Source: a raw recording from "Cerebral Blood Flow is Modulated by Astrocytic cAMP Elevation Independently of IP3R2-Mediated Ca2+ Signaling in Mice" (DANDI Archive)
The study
Astrocytes wrap the brain's blood vessels. The authors ask whether raising astrocyte cAMP affects vessel diameter, and whether calcium release through the IP3 receptor type 2 (IP3R2) is needed. bPAC, a bacterial enzyme that makes cAMP under blue light, is expressed in mouse cortical astrocytes by AAV. Control mice, IP3R2 knockouts, startle and whisker stimulation are comparisons.

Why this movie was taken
It is one of many recordings of bPAC and control mice given a 1 s blue-light pulse; it was not chosen for what it shows. Awake female bPAC mouse, 12 weeks, somatosensory cortex from above, one-photon macroscope. The file metadata name an Itpr2 (IP3R2) mutant strain, but the caption does not state IP3R2 genotype, so this is unsure. Albumin-mScarlet labels plasma; cAMP and calcium are not shown. Left: fluorescence. Right: smoothed change from the first 14 s, -5% (black) to +5% (white). Bright lines on both walls mean widening, dark lines narrowing, one of each movement. Clip 0 to 89.4 s, 0.6 s per frame (3 raw frames averaged), an excerpt of a longer recording. Blue light 14.2 to 15.2 s; its leak can dim all vessels then. Small sideways shifts and broad brightness changes were corrected; slow, even brightening may be background bleaching. Scale not recorded; view may be rotated or mirrored.

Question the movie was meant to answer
Do surface vessels change diameter around the blue-light pulse, and if so which ones, in which direction, when and for how long?

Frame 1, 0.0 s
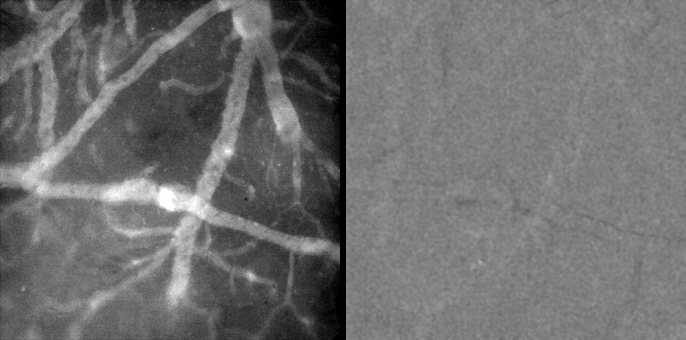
The pial vessels on the surface of somatosensory cortex are near their resting diameter, before any blue light. Albumin-mScarlet fills their plasma, so each bright trunk is a lumen. Several trunks join or cross, fine branches spread between them, and two wide vessels end bluntly, probably where they dive into the cortex. Arteries and veins cannot be told apart with certainty here, though the long trunk that crosses another one is a candidate artery.

Arterial smooth muscle sets diameter by contracting or relaxing, while veins have little muscle and mostly follow pressure and flow. Below the surface, astrocyte endfeet wrap the vessels, and astrocyte processes in the glia limitans lie beneath the pial ones. They can release vasoactive signals such as prostaglandins, potassium or adenosine. The pulse will make bPAC raise cAMP in astrocytes, testing whether this cell type alone can shift vascular tone, and whether IP3R2 calcium release is required. Neither signal is visible, and this animal's genotype is uncertain.

The change map is nearly flat. A faint dark line follows part of the crossing trunk, mainly one wall, so it could be slight narrowing relative to the baseline average or a small movement. Awake vessels also fluctuate spontaneously, so later changes must exceed this.

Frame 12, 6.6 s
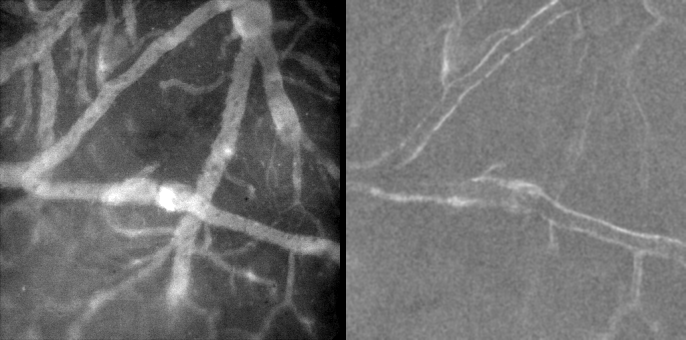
The arteries have dilated on their own, more than 7 s before the blue light, so a bPAC pulse cannot be the cause. The crossing trunk, the diagonal trunk joined to it and some of their side branches were about 3 to 4% narrow near 1.2 s, close to average by about 4 s, and briefly narrow again at 4.8 s. They then widened within roughly 2 s to about 10% above average. By 6.6 s the diagonal trunk and the far part of the crossing trunk brighten along both walls, which a sideways shift would not produce. The nearer part widens mainly along one wall.

The small forked branch off the far crossing trunk widens first, at 5.4 s, while the trunks are still unchanged. This fits relaxation that starts in small arterioles and spreads upstream into pial arteries, as happens after sensory stimulation in other awake mice (PMC7481125).

The trunk being crossed shows only faint edges, which strengthens the case that it is a vein and the other two are arteries. Smooth muscle has probably relaxed, perhaps through arousal, movement or local neuronal activity, none of which is recorded here. At 5.4 s the trunks' lumens dimmed slightly, possibly because red cells displaced labelled plasma, or because of brief motion. Because this dilation falls inside the baseline window, it raises the average, so the early dark lines partly reflect that.

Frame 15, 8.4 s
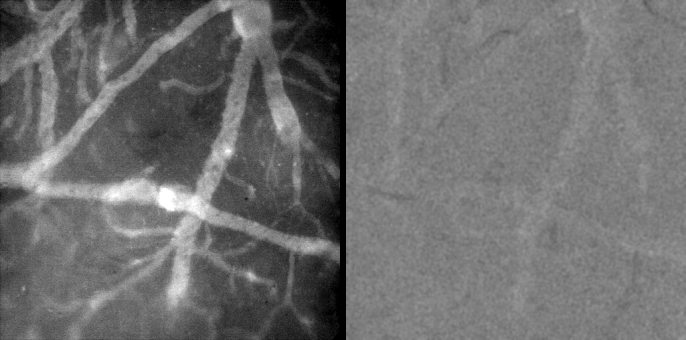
The arteries have returned to about their average diameter, ending a spontaneous dilation that took about 2 s to rise and under 2 s to fall. The paired bright lines on the walls of the diagonal trunk and the crossing trunk weaken at 7.2 s, are faint by 7.8 s and nearly gone at 8.4 s. Short dark segments on a side branch and the near crossing trunk hint that narrowing has begun there. Smooth muscle has probably regained tone, either as part of slow vasomotion (near 0.1 Hz in other awake mice) or after a brief arousal or movement.

Meanwhile, the presumed vein and the neighbouring branch that meets it at the wide blunt end brighten faintly across their lumens from 7.2 s, without sharp wall lines. This could be more plasma relative to red cells, or slight filling in depth, following the arterial flow pulse. The different timing supports the artery–vein assignment. The blue light is still nearly 6 s away.

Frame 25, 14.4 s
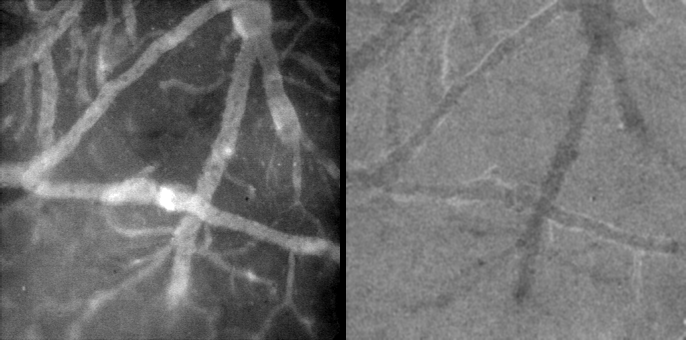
The arteries widen sharply as the blue light comes on, by about 4 to 6% of their diameter, but this is probably too early for astrocytic cAMP to be the cause. Since the first dilation they had kept fluctuating weakly: about 4% narrow at 10.8 s, 2% wide at 12.0 s and 3% narrow again at 13.2 s, with dark lines along parts of both walls. By 14.4 s this has reversed. Bright lines flank the far crossing trunk on both sides, and the diagonal trunk, near crossing trunk and several side branches brighten along one or both walls.

The pulse is at most a fraction of a second old. In neurons, the bPAC-driven cAMP signal peaks a little over 1 s after light (PMC8522238), and astrocytes must then release a signal before smooth muscle can relax. A spontaneous cycle could coincide by chance. However, control mice given the same pulse in this study's recordings also dilate within a few seconds of it, so a response to the light itself is at least as likely: arousal by the flash, or direct relaxation of smooth muscle by blue light, as reported in mice without any light-sensitive protein (PMC5290324).

The lumens darken in all trunks, which fits light leak rather than plasma loss. Leak dimming would not brighten walls, so the arterial widening looks real. The presumed vein dims without bright walls, as expected of a passive vessel.

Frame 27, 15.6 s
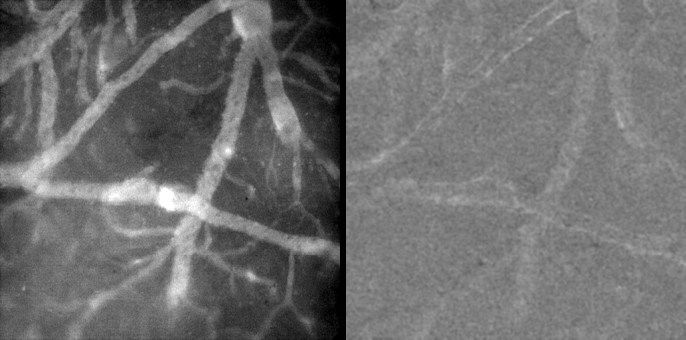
The arterial dilation peaks at about 5 to 8% and then begins to fade as the light pulse ends, so it does not look like a lasting bPAC response. At 15.0 s bright lines flank both walls of the diagonal and crossing trunks, showing that both have widened. By 15.6 s these lines are thinner and fainter, with the trunks still roughly 3 to 6% wide, as smooth muscle probably regains tone. A similar early dilation follows the pulse in control mice, so arousal by the flash or direct relaxation by blue light explains it without astrocyte cAMP. bPAC has probably begun raising cAMP, but no sustained arterial effect is visible yet.

The presumed vein and its neighbouring branch lose most of their dimming by 15.0 s and turn slightly brighter than baseline across the lumen by 15.6 s. The loss of dimming fits light leak ending with the pulse. The extra brightness, again following an arterial dilation by about a second and mostly without paired wall lines, repeats the 8.4 s pattern and probably reflects more labelled plasma or slight filling in depth. One bright wall on the neighbouring branch is not enough to show venous widening.

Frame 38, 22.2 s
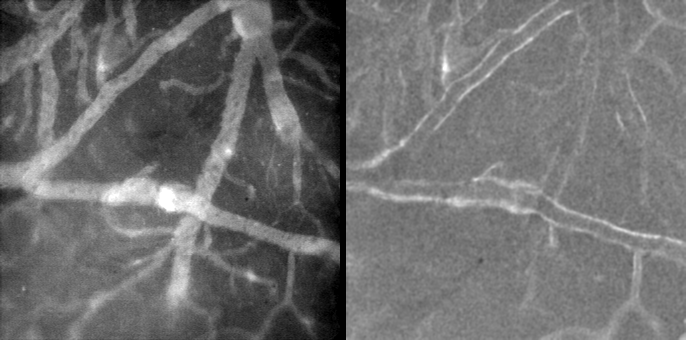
The arteries have begun a new dilation that is a better candidate for a bPAC response than the earlier ones. After the light-onset dilation they stayed about 3 to 5% wide until 17.4 s and came close to average only at 18.6 s. They widened again from about 19.2 s, roughly 5 s after blue-light onset. Bright lines flank both walls of the diagonal and crossing trunks by 19.8 s, when the far crossing trunk is about 8% wide, weaken at 21.0 s, then become strongest at 22.2 s, at about 11%. The forked branch off the far crossing trunk and several side branches also brighten, so relaxation probably extends into smaller arterioles.

This delay leaves time for astrocytic cAMP to rise, for a vasoactive signal to be released and for smooth muscle to relax. However, at 22.2 s the dilation is only slightly larger than the spontaneous one at 6.6 s, and arousal outlasting the flash could also drive it. Whether it outlasts them will be more telling.

The presumed vein brightens faintly across its lumen at 21.0 s and has only thin wall lines at 22.2 s. Its neighbouring branch now shows short lines on both walls, so slight passive widening is possible.

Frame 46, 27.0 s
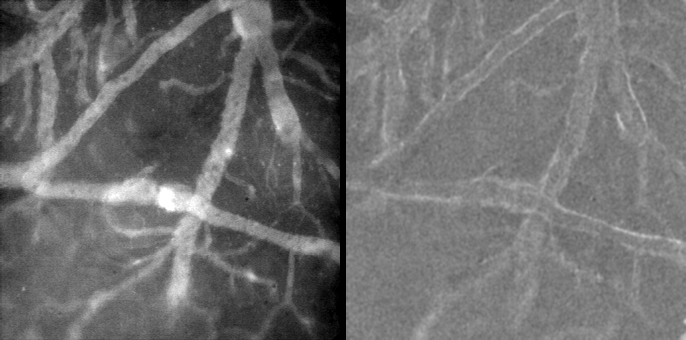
The arteries have held their dilation for several seconds and are only now regaining some tone, so this response outlasts the pre-light cycles. Both walls of the diagonal and far crossing trunks stay bright from 22.2 to 25.8 s, at roughly 10 to 13% above resting width, then fade at 26.4 s to about half of that at 27.0 s. The forked branch fades with them. Counting from 19.2 s, the widening has lasted nearly 8 s, against about 3 s for the dilation that peaked at 6.6 s. This strengthens the case for a bPAC contribution: astrocytic cAMP could outlast the 1 s pulse and keep smooth muscle relaxed. A longer arousal or movement remains possible.

As the arteries narrow, the presumed vein brightens across its lumen at 26.4 to 27.0 s, as do the small vessels joining it beyond the crossing. This again follows arterial dilation and probably reflects more labelled plasma or filling. The vein has also widened by roughly 3%, with faint lines on both walls, and does not narrow with the arteries, as expected of slow passive distension by the extra inflow. The neighbouring branch keeps its short wall lines.

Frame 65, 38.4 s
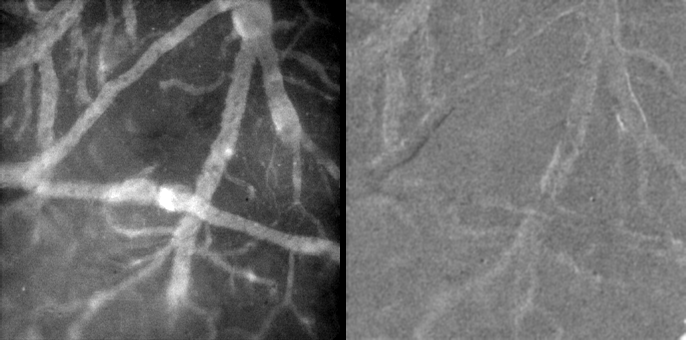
The arteries widened again in repeated waves before returning to about average diameter. Both walls of much of the diagonal and crossing trunks brighten near 29.4, 32.4 and 36.6 s, when the far crossing trunk is about 11 to 12% wide, and the forked branch widens with them. Near 30.6 and 35.4 s it falls to about 5 and 3%, and the wall lines weaken without vanishing everywhere.

Arterial diameter thus stays above baseline from 19.2 s to about 37 s. A sustained astrocytic cAMP signal could have lowered smooth-muscle tone while vasomotion continued on top. Repeated arousal or movement could do the same. Waves 3 to 4 s apart lie at or just beyond the fast end of the 0.05 to 0.25 Hz range used for vasomotion in other awake mice (PMC12361817). By 38.4 s the paired lines are largely gone. A dark line on one wall of the diagonal trunk near its junction may be local narrowing or a small shift.

The presumed vein again looks brighter across its lumen at 34.8 and 38.4 s, as the arteries narrow. It stays roughly 3 to 4% wide through the arterial waves, so its distension is slow and smooths them out. Its neighbouring branch keeps its wall lines.

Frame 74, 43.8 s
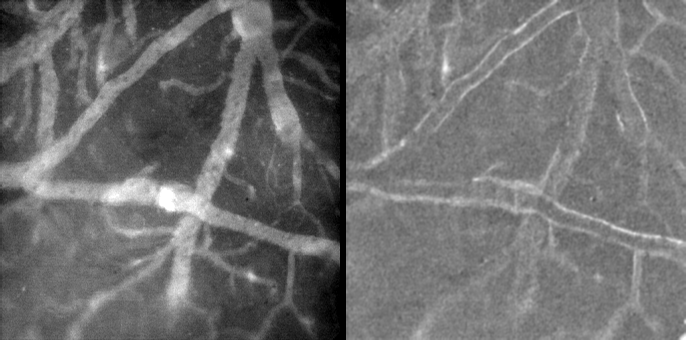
The arteries have dilated again about 29 s after the light pulse, almost to the width they held at 22 to 26 s. Both walls of the far crossing trunk and the upper diagonal trunk brighten by 39.6 s, weaken at 40.2 s, strengthen at 41.4 s, dip at 42.6 s and are strongest at 43.8 s, when the trunks are about 7 to 12% wide. The forked branch widens with them. The diagonal trunk's dark line is gone by 39.6 s; near its junction, widening shows mainly on one wall.

Smooth muscle is probably still at lowered average tone, with faster fluctuations on top. bPAC could support this only indirectly by now: in neurons, its cAMP signal halves about 10 s after its peak (PMC8522238), so slower clearance in astrocytes or lasting downstream signals would be needed. Each wave could still come from arousal or movement, and no light-free stretch of similar length is shown for comparison.

The presumed vein changes little and stays roughly 3 to 4% wide with faint wall lines, so the new widening is mainly arterial.

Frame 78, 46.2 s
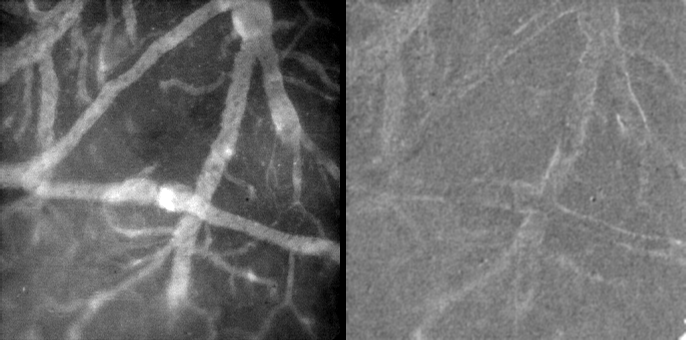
The arteries have regained tone abruptly, ending the latest dilation. Both walls of the diagonal and crossing trunks stay bright through 45.0 s, then weaken at 45.6 s and are mostly gone at 46.2 s, apart from traces that are clearest on the far crossing trunk. The forked branch fades with them, so smooth muscle probably contracts almost together across the arterial network.

A fall of about 1.2 s resembles the end of the pre-light dilation at 8.4 s. Gradual clearance of astrocytic cAMP would not by itself produce such a sharp drop; a shared drive, such as the end of an arousal or movement, or synchronised vasomotion, fits better. A lower average tone set by bPAC could still lie beneath, and earlier troughs were followed by new waves.

The presumed vein and the small vessels joining it beyond the crossing brighten across their lumens as the arteries narrow, again probably more plasma or filling. Its neighbouring branch keeps its wall lines, so this change does not track each arterial wave and may be slow passive distension or displacement.

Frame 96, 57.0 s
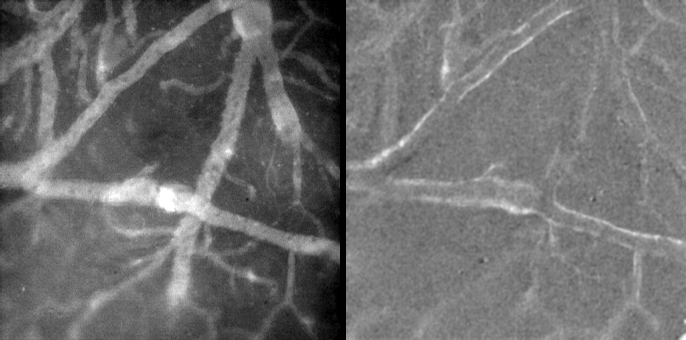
The arteries are dilating strongly again, about 43 s after blue-light onset, after several weaker waves. The diagonal and crossing trunks stayed only about 3 to 8% wide from 46.8 to 50.4 s, returned close to average diameter at 51.6 s, widened again near 52.8 s to about 8% and narrowed to about 2% at 55.8 s. By 57.0 s they are about 10% wide, with bright lines on both walls along much of both trunks, and the forked branch and other side branches widen with them. Near its junction, the diagonal trunk brightens on one wall and darkens slightly on the other, so some displacement is mixed in there.

Smooth muscle probably relaxed across the network within little more than 1 s. Steadily declining astrocytic cAMP would not alone produce a stronger wave after weaker ones; renewed arousal, movement or vasomotion fits better, perhaps over a tone still lowered by bPAC.

The presumed vein brightens across its lumen at 55.8 s and fades as the arteries widen. It also thins by about 1 to 2% between about 54.6 and 57.0 s, and its neighbouring branch loses its short wall lines. These changes, with the shift near the junction, could mark a body movement: in other mice, running onset lowers blood content in large draining veins before arteries fill (PMC11931294). Behaviour is not recorded, so this is a guess.

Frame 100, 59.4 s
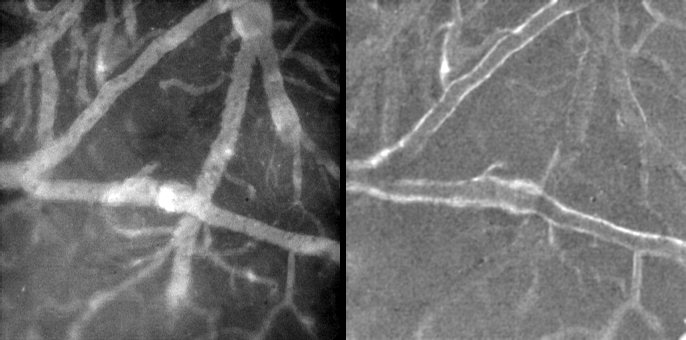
The arteries are still dilating and are now wider than at any earlier moment, so smooth muscle has been relaxing for over 3 s, since the trough at 55.8 s. Both walls of the crossing trunk brighten step by step, most quickly from 57.0 to 57.6 s, and by 59.4 s are flanked nearly from end to end. The far crossing trunk and diagonal trunk are then about 17 to 18% wider than at rest and the near crossing trunk about 15 to 24%, against at most about 15% in the waves after the light. On the diagonal trunk, the second wall's line lengthens toward the junction, where the slight darkening fades. Widening there is therefore catching up with the rest, although some displacement may remain. The side branch joining the diagonal trunk and the forked branch stay widened.

The relaxation is slower and larger than in the pre-light cycles. About 45 s after the light began, lingering astrocyte cAMP or its downstream signals could lower tone, but a growing response this late fits prolonged arousal or movement at least as well; running strongly dilates these arteries in other mice (PMC7556878).

The presumed vein shows only faint edges, and its neighbouring branch a line mainly on one wall, so the new widening remains arterial.

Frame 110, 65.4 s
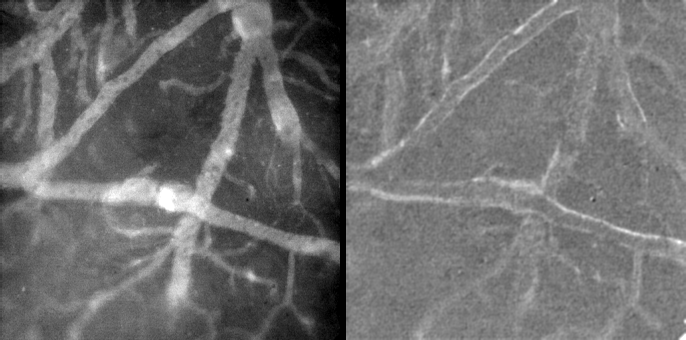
The arteries stay strongly dilated but give up and regain some width in about a 4 s cycle. Both walls of the diagonal and crossing trunks fade from 59.4 to 61.2 s without losing their lines, recover fully by 63.0 s, then fade again to thin lines at 65.4 s. The far crossing trunk goes from about 17% above resting width to 11%, back to 18% and down to 10%. The side branch joining the diagonal trunk and the forked branch follow the same sequence, so smooth muscle probably relaxes and contracts together across the network.

The troughs at 61.2 and 65.4 s are as wide as the peak of the pre-light dilation, unlike the trough at 46.2 s, which fits fast fluctuations over lowered average tone. About 50 s after the light, lingering bPAC effects remain possible, but so does prolonged arousal or movement. Near the junction the diagonal trunk still brightens mainly on one wall, so displacement remains mixed in.

As the arteries narrow, the presumed vein and its small tributaries again brighten across their lumens, as does a vessel beside the diagonal trunk, possibly another venule. This repeats the delayed plasma or filling pattern.

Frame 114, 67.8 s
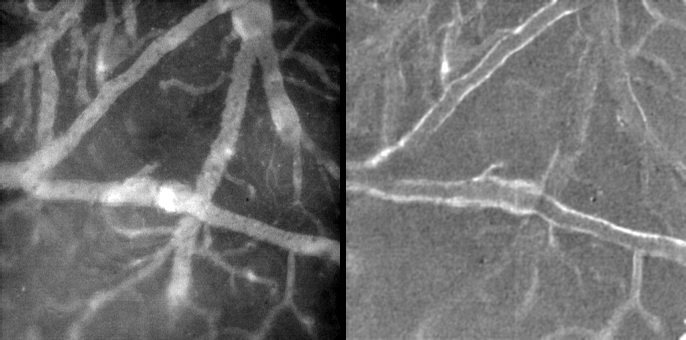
The arteries are dilating again from a trough that stayed about 10% above baseline, so smooth muscle is relaxing from an already lowered tone. Wall lines on the diagonal and crossing trunks stay thin until 66.0 s, then strengthen steadily on both sides through 67.8 s, when the far crossing trunk is about 17% wide. This comes about 5 s after the 63.0 s peak, so the fast cycle continues.

The relaxation probably reaches small arterioles. The forked branch, the side branch joining the diagonal trunk and short offshoots of the crossing trunk all brighten as the trunks widen. Across the recording the forked branch and offshoots lead the trunks by a fraction of a second, which favours arteriolar dilation spreading upstream over the plasma signal of the veins, which lags by about 1 s. A thin branched vessel beyond the presumed vein's neighbour also leads and may be another arteriole. The presumed vein and its tributaries instead fade.

Nearly 54 s after light onset, lingering bPAC-driven signals could sustain the low tone, but the rhythmic regrowth suggests vasomotion, arousal or movement on top. Near its junction, the diagonal trunk still brightens mainly along one wall.

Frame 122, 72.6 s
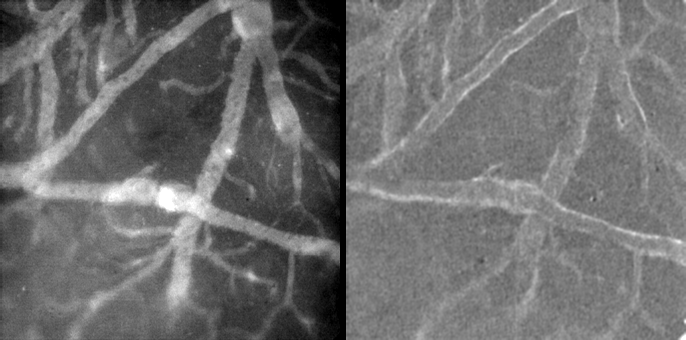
The arteries are regaining tone in steps from their widest point, about 54 s after light onset. At 68.4 s the far crossing trunk is about 19% and part of the near trunk about 26% wider than at rest, the largest dilation so far. Both walls of the diagonal and crossing trunks then fade quickly by 69.6 to 70.2 s, recover only partly by 71.4 s, to about 15% on the far trunk, and thin again at 72.6 s. The forked branch and the side branch joining the diagonal trunk rise and fall with them, so smooth muscle still probably acts together across the network.

The arteries remain about 8 to 12% wide at 72.6 s, as wide as at the peak of the pre-light dilation. Waning astrocytic cAMP could let tone recover beneath the fast cycle, but a fading arousal or movement would look the same, and stronger waves have followed weak ones before.

The presumed vein and its tributaries brighten across their lumens from 69.6 s and most broadly at 72.6 s, repeating the delayed plasma or filling pattern. The vein is also slowly widening, to roughly 3 to 6% above rest, as it did after the first sustained dilation. Its neighbour keeps a line mainly on one wall.

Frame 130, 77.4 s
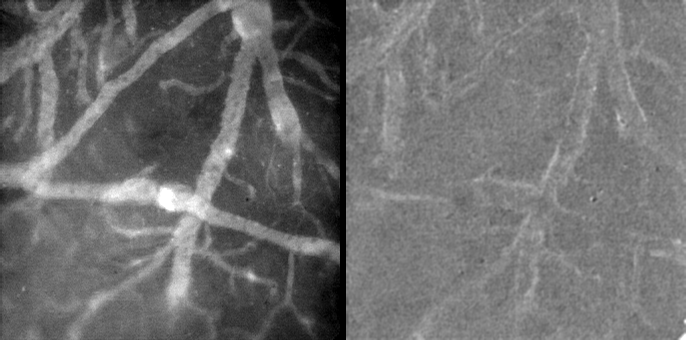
The arteries have regained nearly all their tone, returning to within about 3% of average diameter about 63 s after light onset, after one more small dilation. Both walls of the diagonal and crossing trunks thin by 73.8 s, recover modestly by 75.0 s to about 7 to 10%, then fade quickly at 75.6 s and are mostly gone by 77.4 s. The forked branch and other side branches fade with them, so smooth muscle probably contracts across the network.

The traces left on the near crossing trunk lie on one wall at a time, so they could be displacement as much as residual widening. Weaker waves and a deeper trough fit waning cAMP-driven relaxation, but the fast final drop again resembles an ending arousal or movement, and earlier troughs were followed by new waves.

The presumed vein is now roughly 4 to 6% wider than at rest, with thin lines along parts of both walls, and has kept widening while the arteries narrow. Veins distended by a long arterial dilation would empty slowly in this way. The possible venule beside the diagonal trunk also stays wide and bright across its lumen, probably from plasma or filling.

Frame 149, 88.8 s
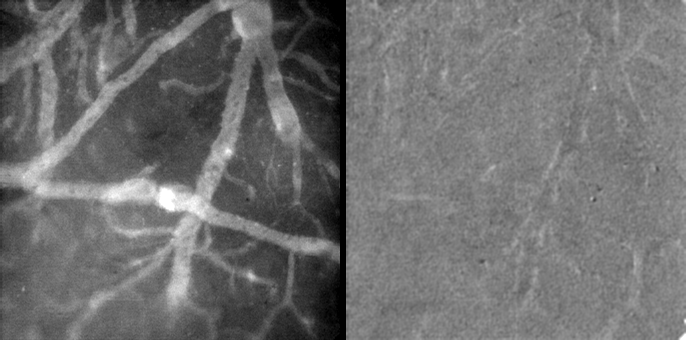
The arteries are back near baseline diameter about 75 s after light onset, after a few last weak waves. Near 78.6, 80.4 and 84.6 s the diagonal and crossing trunks widen by about 2 to 7%, and the forked branch widens with them, although the bright lines lie mostly on one wall at a time and some displacement is mixed in. From 85.8 to 88.2 s the trunks are at or slightly below average, by up to about 3%, with dark lines along one wall of the diagonal trunk and of the far crossing trunk. This is no narrower than the troughs before the light. By 88.8 s the lines are gone.

The presumed vein stays bright across its lumen at 85.2 s, after the arteries have settled, and its brightness fades last, by 88.8 s. Its upper part has narrowed toward its resting width, while the part below the crossing stays about 5% wide, as expected if it empties slowly. The possible venule beside the diagonal trunk also fades. This return suggests real plasma or filling changes rather than background bleaching.

Repeated arterial dilations from about 19 s, weakening after 68 s, could include a slowly cleared cAMP effect. Without a light-free comparison, prolonged arousal or movement remains possible, and IP3R2's role cannot be judged.

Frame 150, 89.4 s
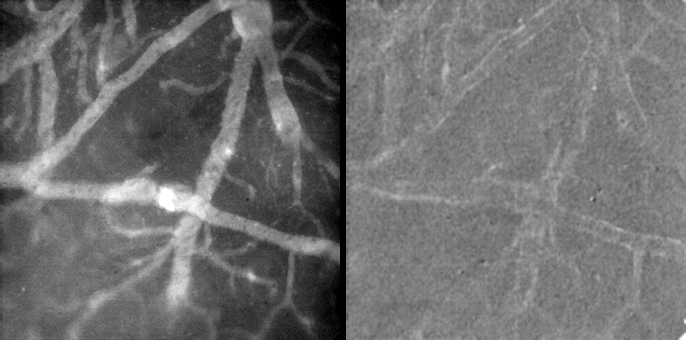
The arteries have started to dilate again as the clip ends, about 75 s after light onset. From slightly below average at 88.2 s they have reached about 2 to 6% above it. Thin bright lines appear on both walls of the upper diagonal trunk and the far crossing trunk, while the near crossing trunk brightens mainly along one wall. The forked branch brightens too, and had already begun to widen at 88.8 s, so relaxation is probably shared across the network and again starts early in a small branch.

The dilation is weak so far, and its final size and duration are unknown. Such a quick, synchronous start fits vasomotion, arousal or movement better than astrocytic cAMP, which should be declining by now, although a slightly lowered tone could persist. It shows that the fluctuations seen before the light continue after the large waves have faded.

The presumed vein has short, faint lines on both walls near the crossing, and its lower part is still about 5% wide, which fits distension left over from the long dilation, although some displacement cannot be excluded.

